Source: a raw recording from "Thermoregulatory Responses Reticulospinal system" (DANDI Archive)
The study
The authors image hindbrain and midbrain neurons in head-fixed, tail-free larval zebrafish warmed by a laser, to study how these neurons encode temperature and swimming. Reticulospinal neurons, which carry motor commands to the spinal cord, were backfilled with Texas Red dextran.

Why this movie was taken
To record activity in one horizontal two-photon plane of a 6-day-old mitfa -/-; elavl3-H2B:GCaMP6s +/- larva, tail end up. Left: green is nuclear GCaMP6s (brightens slowly with calcium); magenta is a still red-channel mean (backfilled cells and axons plus background speckle), so it cannot change. Right: GCaMP6s rise above each pixel's 30th percentile, scaled by photon noise. Each frame averages 7 raw frames (about 2.9 s); 0 to 490.3 s, 168 frames; 0.868 µm pixels. Temperature starts near 22.6 °C, passes 26 °C by about 24 s, then varies between about 24.7 and 27.8 °C (highs near 90, 230, 270, 340, 456-480 s; lows near 195 and 435 s). Tail movements: 15, 18-21, 25, 82, 85, 86, 94, 195, 231, 233, 266, 336, 338, 342, 440, 460 s; weak ones may be missed. No motion or bleaching correction; flicker is photon noise, and focus drift or movement can change brightness.

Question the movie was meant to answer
Do any nuclei in this plane change brightness with temperature or tail movements, and if so where and when?

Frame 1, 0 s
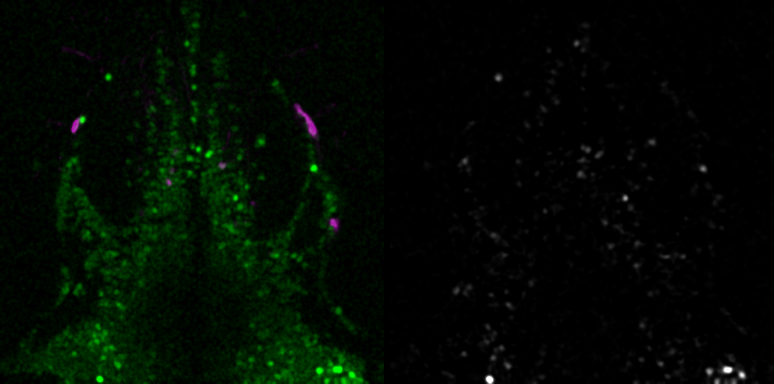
This is the brain of a 6-day-old zebrafish, cut optically through the hindbrain, with more rostral tissue, probably midbrain, at the end away from the tail. Hindbrain neurons line up in columns beside the midline. The poorly labelled ovals flanking them, edged by thin rows of nuclei, are probably neuropil and fibre tracts, since the H2B tag confines GCaMP6s to nuclei.

In other work, trigeminal and other sensory neurons pass heat information to hindbrain circuits, which shape swimming through reticulospinal neurons projecting to the spinal cord. Nuclear calcium follows firing slowly, so a brief burst should appear as a rise lasting several seconds. The experiment asks which neurons follow laser warming, which follow tail movements, and which do neither. Few somata here carry the backfill: small medial spots may be reticulospinal cells, while the long lateral structures could be trapped dye.

The fish is near its coolest, about 22.6 °C, with no tail movement recorded yet. Most nuclei sit close to their own baseline, but a rostrolateral cluster on one side and a single rostral nucleus on the other are clearly elevated, and a few hindbrain nuclei weakly so. Those cells are probably already active, either spontaneously or as a response to cool or scan onset; one frame cannot separate these. Brightness alone may simply reflect expression.

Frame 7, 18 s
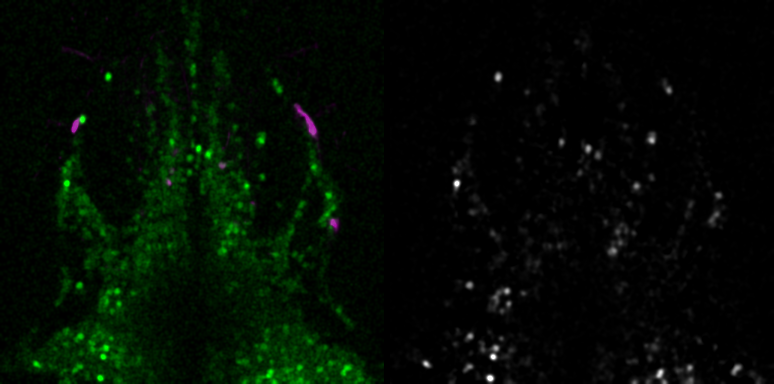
Groups of neurons in the rostral tissue, probably midbrain, fire one after another on the two sides. The rostrolateral cluster active at the start fades over about 12 s. On the opposite side, rostral nuclei and a small ring of nuclei just caudal to them rise sharply by 6 s, are strongest around 9-12 s, then decline, the ring more slowly. These bursts begin before the first recorded tail movement (15 s), so that swim did not trigger them. Their rise and fall while the fish warms suggests spontaneous local assemblies, as known from larval tectum, though a transient response to warming remains possible. The single rostral nucleus stays elevated throughout.

At 18 s, during the second bout, a different set brightens: scattered hindbrain nuclei along both lateral edges and a medial group on one side. This could be motor-related or heat-driven activity, but movement may have shifted nuclei into focus, so this one frame cannot settle it.

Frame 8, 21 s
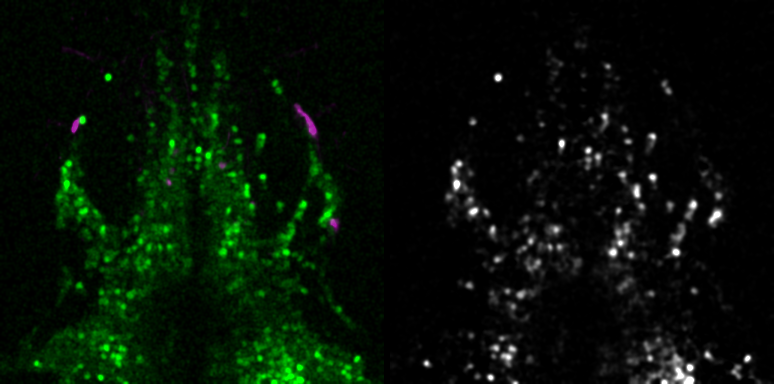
Neurons across much of the hindbrain are now raised together on both sides, in the frame that covers the end of the 18-21 s bout. The medial group and lateral-edge nuclei that were weakly raised at 18 s are much brighter in the same places, and they are joined by nuclei on the opposite medial side and an oblique row beside the neuropil. Build-up in the same cells favours real calcium entry, smoothed by slow nuclear GCaMP6s, over sideways displacement. Several nuclei do carry faint tails in a common direction, so the tissue probably jerked briefly, and a focus change could add to the rise.

Rostral tissue joins the episode. The early ring fades further, but other nuclei on both sides brighten in this same frame, most strongly a medial group on the side opposite the ring. The timing fits swim-related recruitment of both regions, whether motor drive, sensory feedback or arousal, but temperature is also nearing 26 °C. A later swim at steady temperature, or warming without one, would separate these.

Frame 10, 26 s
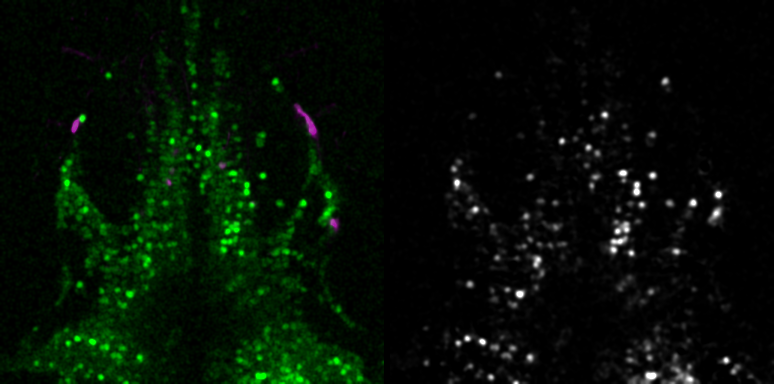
Hindbrain neurons hold their recruitment through the 25 s tail movement and become lopsided. The medial row on one side keeps building from 21 to 26 s, and the nuclei active on that side stay at about their 21 s level, whereas those on the other side slip to roughly 70% of it. The lateral-edge nuclei and the oblique row weaken to between half and two thirds on most of their length, but they have not gone out.

In other larvae nuclear GCaMP6s decays with a time constant of 3.5-4.1 s (PMC8154985), so activity left to itself since 21 s should by now have fallen to about a quarter. The 25 s movement therefore probably renewed calcium entry rather than passing unanswered, although it recruits no fresh population. The nuclei also look sharper than at 21 s, so the haze in that frame was partly movement.

Temperature has now passed 26 °C, so the one-sided row could reflect turn direction, asymmetric state or warmth. In the rostral tissue, activity dims on one side while a row of nuclei brightens on the other, so local assemblies there keep changing.

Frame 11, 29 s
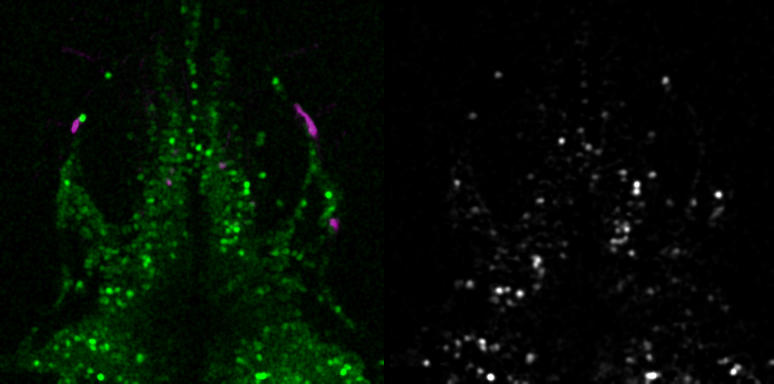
Most of the one-sided medial hindbrain cluster is now decaying. Its nuclei fade together but stay visible in the same places, as slow nuclear calcium clearance after a burst would produce. No tail movement is recorded since 25 s and the water is presumably still warm, so these cells do not simply track warmth; a swim-linked burst or an adapting heat response both remain possible. Two adjacent nuclei at the lateral margin of that cluster stay bright, so they are probably still firing or received a larger calcium load.

On the opposite side, in the rostral hindbrain field, the isolated bright nucleus persists and a near neighbour that was barely raised at 26 s brightens sharply. A single neuron rising while those around it dim is hard to explain by focus drift, so it probably started firing late, spontaneously or with warmth. The remaining lateral-edge nuclei on that side fade. In the rostral tissue, the active nuclei again change on both sides without a new bout, supporting ongoing local activity there.

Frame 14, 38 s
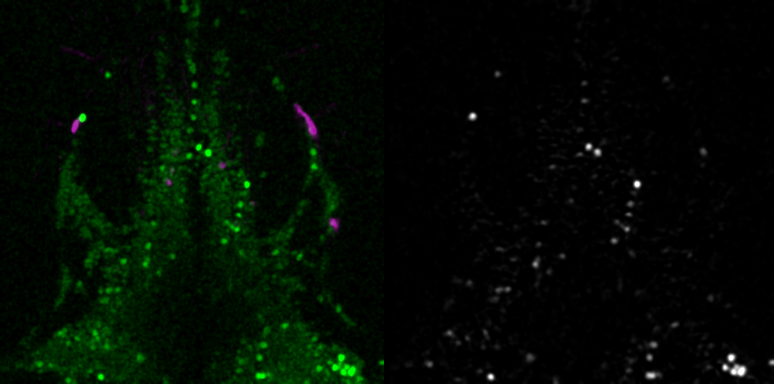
Most of the hindbrain population continues to quiet down with no recorded tail movement. The one-sided medial cluster fades over about 9 s, consistent with slow clearance of nuclear calcium after its earlier burst. Of the adjacent pair at its margin, one nucleus keeps its level throughout and is probably still firing. Its partner falls by about half in each frame from 29 s, the pace of indicator decay in other larvae (3.5-4.1 s, PMC8154985), so it received a large calcium load but has stopped. The bright nucleus in the opposite rostral field decays in the same way, only slightly faster.

Two nuclei beside the midline behave differently. They have been raised since the swims, dip together at 32 s, then recover through 38 s, and a far-lateral nucleus beside backfilled material brightens. Sustained firing after the swims would explain the pair better than slow clearance, though warmth or slow drift could contribute. In the rostral tissue, a tight lateral group flares at 38 s while the opposite side fades, again favouring locally generated activity over a swim response.

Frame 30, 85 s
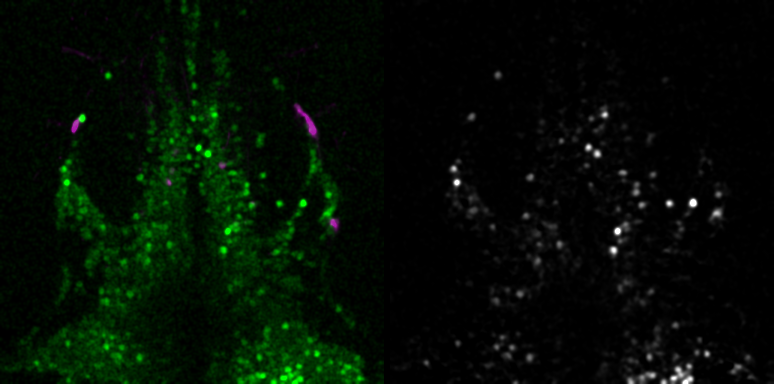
Hindbrain neurons are recruited again on both sides after a long quiet period. From 38 to 76 s, with no recorded tail movement, most hindbrain nuclei settle toward baseline; the persistent margin nucleus and the midline pair outlast the rest but fade too, consistent with firing subsiding. By 85 s, after movement at 82 s and during another at 85 s, lateral-edge nuclei, scattered medial nuclei and the midline pair are raised, with two strong medial nuclei on one side and two isolated cells within the neuropil.

This second association strengthens the swim link, because largely the same nuclei respond as at 21 s. A focus shift would brighten some cells and dim others, and few dim here, so it is a poor explanation. Temperature is also approaching its 90 s high, however. The nuclei look round and unsmeared.

Two caudolateral nuclei on opposite sides are bright together at 70 s without a swim, perhaps through shared input, although one has been flickering since the start. The rostrolateral group that flared at 38 s stays active to 70 s, then fades by 76 s; at 85 s, more medial rostral neurons on that side, those raised with the first swims, respond instead.

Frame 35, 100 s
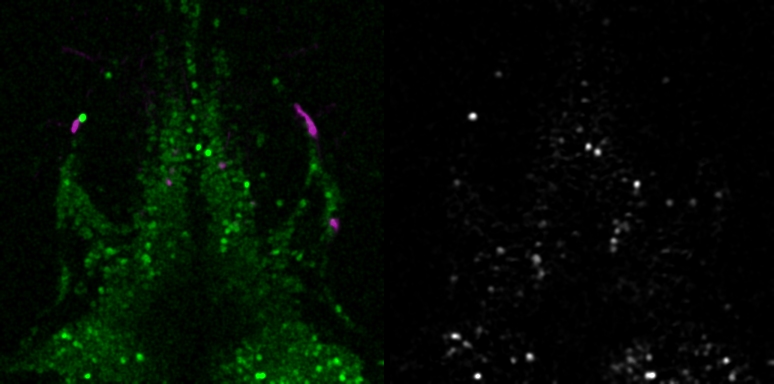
Swim-linked recruitment in the hindbrain peaks at 88 s, just after the 86 s movement, then weakens on both sides by 91 s although temperature is near its high, so warmth alone does not sustain it. Many of the same cells, including the two isolated neuropil cells and the medial row on their side, start to recover at 94 s, in the frame around the next movement, strengthen by 97 s and drop again at 100 s. A second swim-related burst fits the rise. Each drop takes active nuclei to a little under half in one 2.9 s frame, about what nuclear GCaMP6s decay predicts (3.5-4.1 s, PMC8154985), so both look like firing that stops promptly after the swim.

A few neurons break from this pattern. The margin nucleus beside the row holds its level through 91 s and stays bright at 100 s, and the midline pair also persists, so these cells probably keep firing after the swims. A lateral nucleus beside backfilled material brightens at 100 s as most others dim, without a recorded swim.

In rostral tissue, a far-lateral group flares at 88 s and decays by 97 s, which resembles its earlier swim-free bursts, while more medial rostral neurons follow the swims.

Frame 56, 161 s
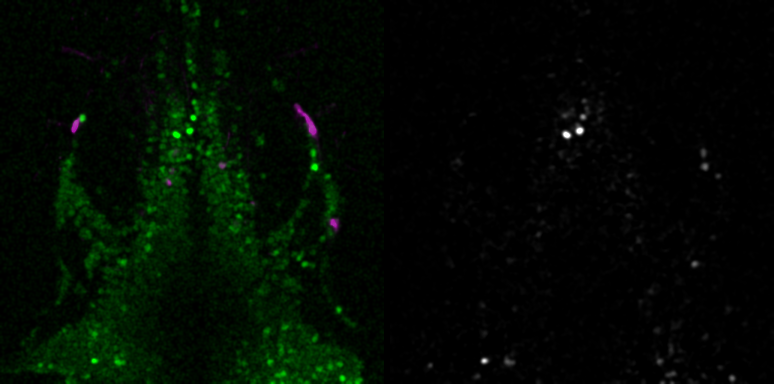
The hindbrain population raised around the swims goes quiet, while a few neurons near the midline take over without any recorded tail movement. The medial row and neuropil cells fade by 112 s and do not return together through 161 s, supporting their link to swim episodes, though the fish is probably cooling from its 90 s high as well. The midline pair persists to about 110 s, flashes once near 123 s and then falls silent. A neuron just caudal to it is raised from about 103 s, and a partner beside it joins from about 114 s and is strong by 126 s. These two flicker together, dipping at 150-153 s and recovering by 161 s. A third midline neighbour brightens at 144 s and then holds nearly steady, so it does not trade places with them. This suggests sustained firing in a small local group more than steady temperature tracking, although cooling-driven input or focus drift could contribute.

Laterally, the nucleus beside backfilled material declines gradually, while two nuclei along the opposite edge brighten, one before the other. In rostral tissue, a tight far-lateral group bursts at 112 s, lingers to 129 s and is quiet by 141 s, strengthening the case that local bursts there need no swim.

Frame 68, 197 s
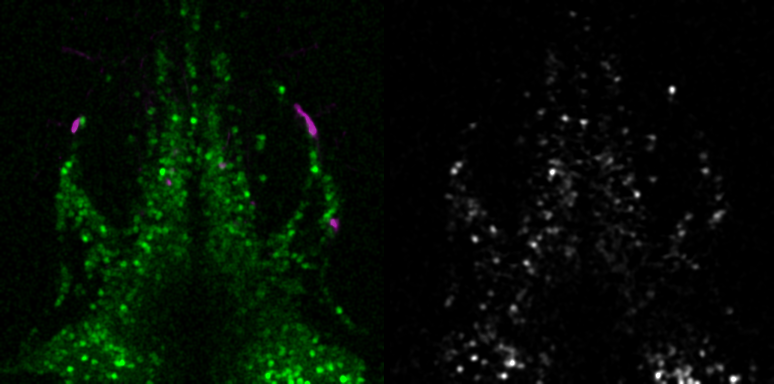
The hindbrain is recruited broadly on both sides at 197 s, just after the 195 s tail movement and with the water near a low of about 25 °C. Recruitment here makes warmth an unlikely common trigger and strengthens the swim link. The population is not simply the earlier one, however. Lateral-edge nuclei and one isolated neuropil cell return, but the strong medial row and the brightest neuropil pair of 85-97 s barely respond, while the opposite medial column and two nuclei flanking the midline do. A different kind of swim, such as a turn the other way, or the cooler water could select another set. Motor drive, sensory feedback and arousal remain possible, and the tissue moves about 1 µm in this frame, so displacement may alter some cells.

Smaller groups change first, with no recorded swim. The caudal midline pair dips at 170-173 s, recovers by 182 s and fades by 191 s beside a steadily bright midline neighbour. A lateral hindbrain nucleus brightens by 176-179 s and persists, while several nuclei at the outer edge of one medial column appear at 191 s, perhaps before the swim or with a missed weak one. Rostral neurons build up from 173 s, including a pair that flares at 185 s. Cooling could contribute, but their staggered timing favours local bursts.

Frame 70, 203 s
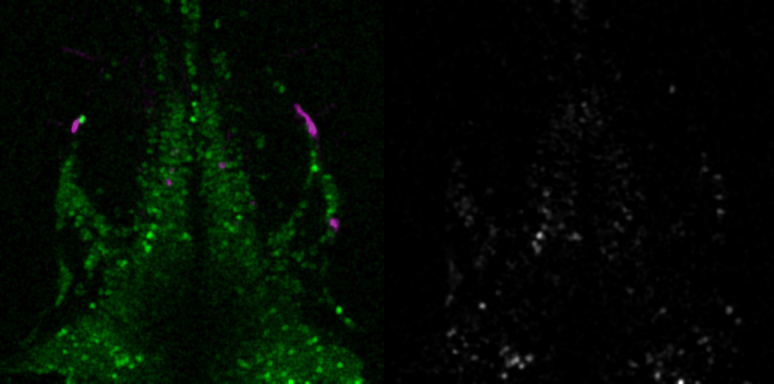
The broad hindbrain episode after the 195 s swim dies away on both sides within about 6 s as the calcium load clears. The nuclei it recruited fall to about half by 200 s and to about a seventh by 203 s. Nuclear GCaMP6s decays with a time constant of 3.5-4.1 s in other larvae (PMC8154985), so the first step fits firing that ends with the swim, and only the second is slightly faster than expected. The tissue returns from its 1 µm displacement over the same frames, which could account for that small excess. The lateral strips lose their separate bright nuclei and regain the even look they have whenever the fish is still.

A few neurons go against the general dimming. At the rostral outer edge of one medial column, a nucleus already raised at 197 s stays bright while a close neighbour rises by 200 s and persists. One of the two nuclei flanking the midline also peaks at 200 s, after the swim has ended. No swim is recorded after 195 s, so these cells may be firing late or beyond the bout.

Rostral neurons dim on both sides, leaving one small group active, without a fresh burst.

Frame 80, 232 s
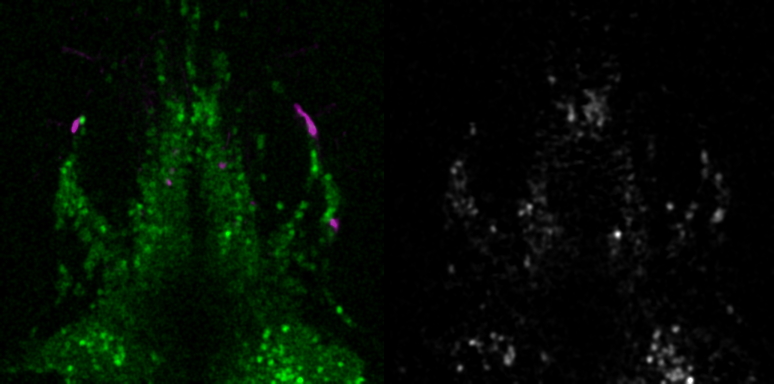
The hindbrain stays quiet as the fish warms from its 195 s low, then brightens on both sides at 232 s, in the frame that follows the 231 s movement and takes in the next at 233 s. Lateral-edge nuclei, medial nuclei (one very bright) and caudal cells beside the midline rise together, again tying the widespread pattern to swimming rather than warmth alone. However, the tissue moves by about 1 µm, nuclei look smeared and the caudal midline signal is hazy, so displacement during the swim blurs individual cells.

The late pair that persisted at 203 s is much weaker by 208 s and near baseline by 211 s, so its extra activity was brief. A lateral nucleus beside backfilled material is bright by 208 s and stays raised through 226 s without a recorded swim. It lies on the opposite side from the cell noted at 38 and 100 s, and it held the same level from about 160 to 194 s while the fish cooled, with only a brief dip around 200 s. Its plateau therefore does not follow warmth; steady firing or slow drift of the plane is likelier.

Rostral groups keep changing: two far-lateral nuclei flare by 223-226 s, before the swim, while the opposite cluster strengthens at 232 s.

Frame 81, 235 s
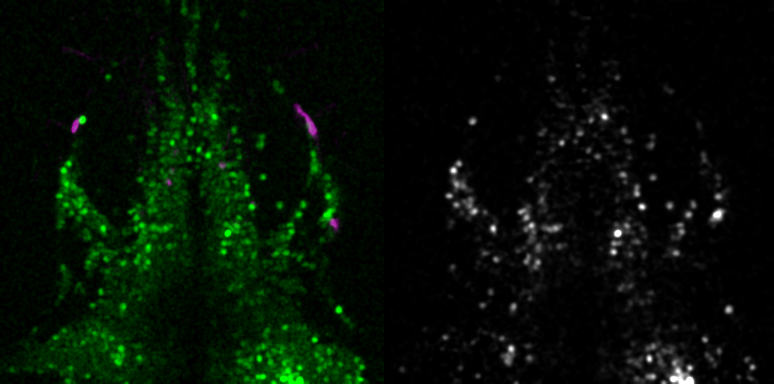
Neurons on both sides of the hindbrain are more strongly recruited after the 231 and 233 s movements, with roughly two in five measurable nuclei raised. Many lateral-edge nuclei and the brightest medial nucleus, already raised at 232 s, brighten further in the same places. Two nuclei just rostral to the latter stand out, and a short medial row appears on the opposite side. Build-up in the same cells after a bout fits slow nuclear calcium accumulation, renewed by the second swim. Warmth near the 230 s high could add to it, though recruitment near the 195 s low argues against warmth as the main cause.

The set closely matches the one at 21 and 88 s, and almost no nucleus dims, so real calcium explains it better than a new focal plane, although steadier tissue sharpens the isolated cells. The hazy caudal midline signal of 232 s resolves into scattered nuclei that are still raised, so movement blurred cells that were responding.

In the rostral tissue, the medial group seen with earlier swims is at its strongest since 21 s. On the other side a few nuclei join it as those that were bursting before the swim dim.

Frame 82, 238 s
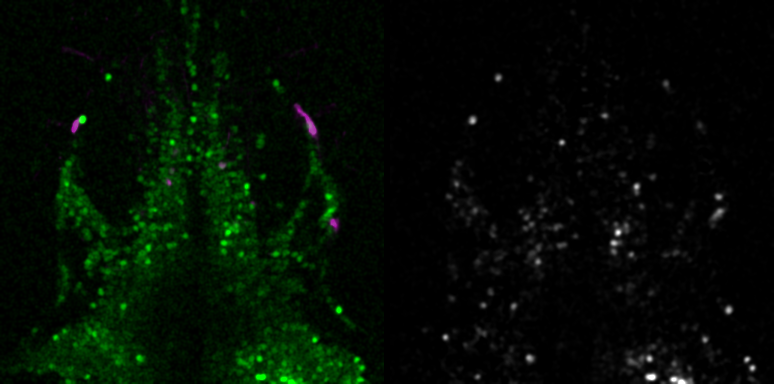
The broad hindbrain recruitment winds down within a frame of the 231 and 233 s movements, although the fish is probably still near its 230 s temperature high. Active nuclei on both sides fall to a little under half, which is the pace of nuclear GCaMP6s decay in other larvae (3.5-4.1 s, PMC8154985), so most of them probably stopped firing when the swim ended. The cells beside and within the neuropil fall faster than that, so a small shift may add to their loss.

Against this common decay, slower cells stand out. The brightest medial nucleus is only moderately weaker, and its immediate rostral neighbour holds its level. A column-edge nucleus farther caudally brightens as its neighbour fades, as it did after the first swims. These neurons probably keep firing beyond the bout. The nucleus beside backfilled material that was raised before the swim has gone, while its counterpart on the other side stays bright. Isolated caudolateral nuclei on both sides appear together, as at 70 s, and one appears near the midline; shared input or a change of focus could explain them.

Rostral clusters dim to about half on both sides in step with the hindbrain, so they share the swim response here.

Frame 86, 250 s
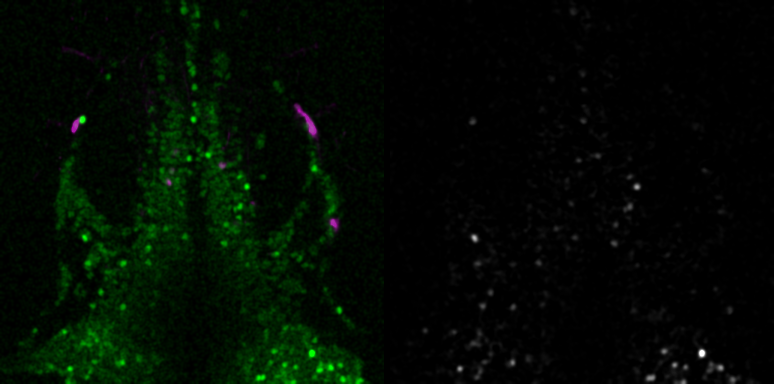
The hindbrain settles again with no recorded tail movement, which fits swim-linked recruitment running down. The medial cluster fades in stages. Its brightest nucleus falls by nearly half at 241 s and to a quarter of that by 244 s, as calcium clears once firing ends. A nucleus just rostral to it declines more slowly, over about 12 s, so it probably fired for longer. The column-edge nucleus outlasts the cluster and probably still fires, while a near neighbour rises modestly from 247 s. Long-lasting activity in this one cell after a swim now resembles its behaviour from 26 to 60 s and after 94 s.

The bright nucleus beside backfilled material dims by 241 s along with other isolated cells, and a depth shift may contribute. On the same side, a lateral nucleus at the rostral border of the neuropil brightens at 250 s. It was already visible but dim, so firing onset is likelier than refocusing.

Rostral neurons fire in turn without a swim: two on one side peak at 241 and 244 s, then one on the other flares from 247 s, supporting local spontaneous activity.

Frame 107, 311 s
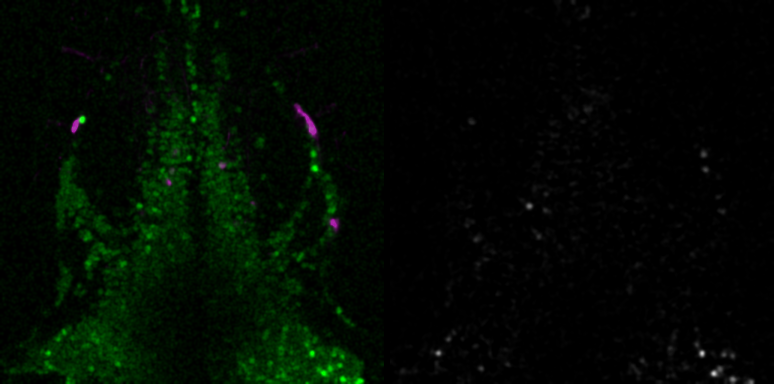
Hindbrain neurons go through another brief, swim-linked recruitment and then quiet down. Most are near baseline at 258 s. From 267 s, just after the 266 s movement, the medial row, isolated neuropil cells, lateral nuclei on both sides and the medial rostral group are raised again, and the hindbrain set matches earlier episodes. The row falls to about a third by 273 s and nearly all are quiet by 282 s, although temperature stays near its high to about 276 s, so warmth does not sustain them. The column-edge nucleus again outlasts the row, until about 280 s.

Without a recorded swim, the nucleus at the rostral border of the neuropil is dim by 258 s, builds up smoothly from 291 to 302 s and fades by 308 s. Such a gradual rise and fall supports a firing burst, as I suggested at 250 s, even though several neighbours and midline nuclei are visible with it at 291 s. On the opposite side, two nuclei beside backfilled material stay modestly raised late on, and a column-edge nucleus brightens at 311 s.

Rostral groups keep changing between bouts, including far-lateral nuclei active from 282 s, probably through local firing.

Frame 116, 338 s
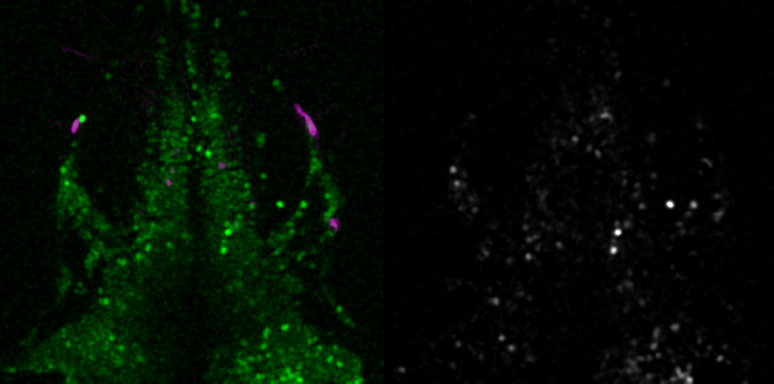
The hindbrain is recruited on both sides again at 338 s, after the 336 s movement and around the next at 338 s. It was quiet at 335 s, although the fish was probably already warm on its way to the 340 s high, so swimming explains the timing better than warmth alone. Two medial nuclei on one side, an isolated neuropil cell and a partner near the lateral edge rise most, as in earlier bouts. The same set responds as at 85-88 s and at 267 s, and the response is about twice as strong on the side of the medial row, which a depth shift alone would not reproduce. A repeated swim direction or state could.

Before the swim, small groups fire without a recorded movement: a few medial nuclei on both sides peak around 323 s, and isolated caudolateral nuclei on opposite sides rise together at 326-329 s, resembling the 70 s pair and supporting shared input. A nucleus beside backfilled material stays raised from 320 to 335 s, possibly with warming, but dims at 338 s.

A rostral cluster flares at 317 s and largely fades by 323 s, another local burst; rostral neurons on the opposite side brighten broadly with the swim.

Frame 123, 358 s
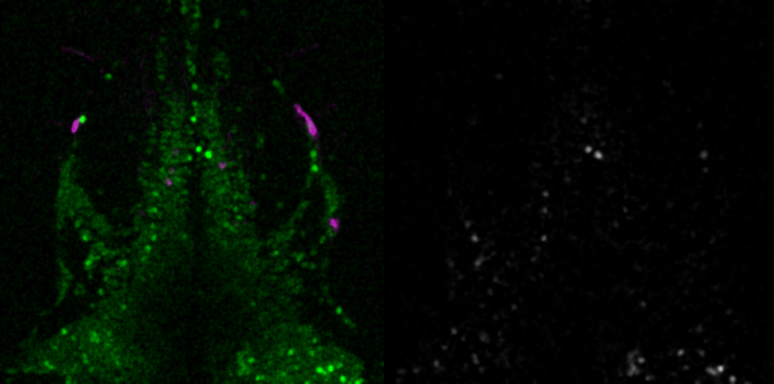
The hindbrain stays recruited through three closely spaced swims, then quiets once they stop. Medial and lateral-edge nuclei on both sides hold or rise at 341 s and peak at 344 s, just after the 342 s movement, with a third cell joining the brightest medial pair. Repeated swims probably renewed calcium entry. By 346 s most nuclei have lost at least half their signal, and by 352 s nearly all are at baseline. The medial row's fall matches nuclear calcium clearance, while some other nuclei drop faster, and the isolated neuropil cell dims at 344 s as others peak, then brightens at 346 s. A small shift in depth may therefore add to this collapse. A column-edge nucleus strengthens to 346 s, then is lost.

The midline pair behaves differently. It switches on with the first of these swims and is still raised at 358 s, well after the row has gone, so a swim seems to start its firing and something else keeps it going. A nucleus beside the backfilled material, on the other side from the one raised before the swims, also brightens from 352 s.

Rostrally, the group active with the swims fades by 352 s, and a few lateral neurons on that side brighten at 358 s, another local burst.

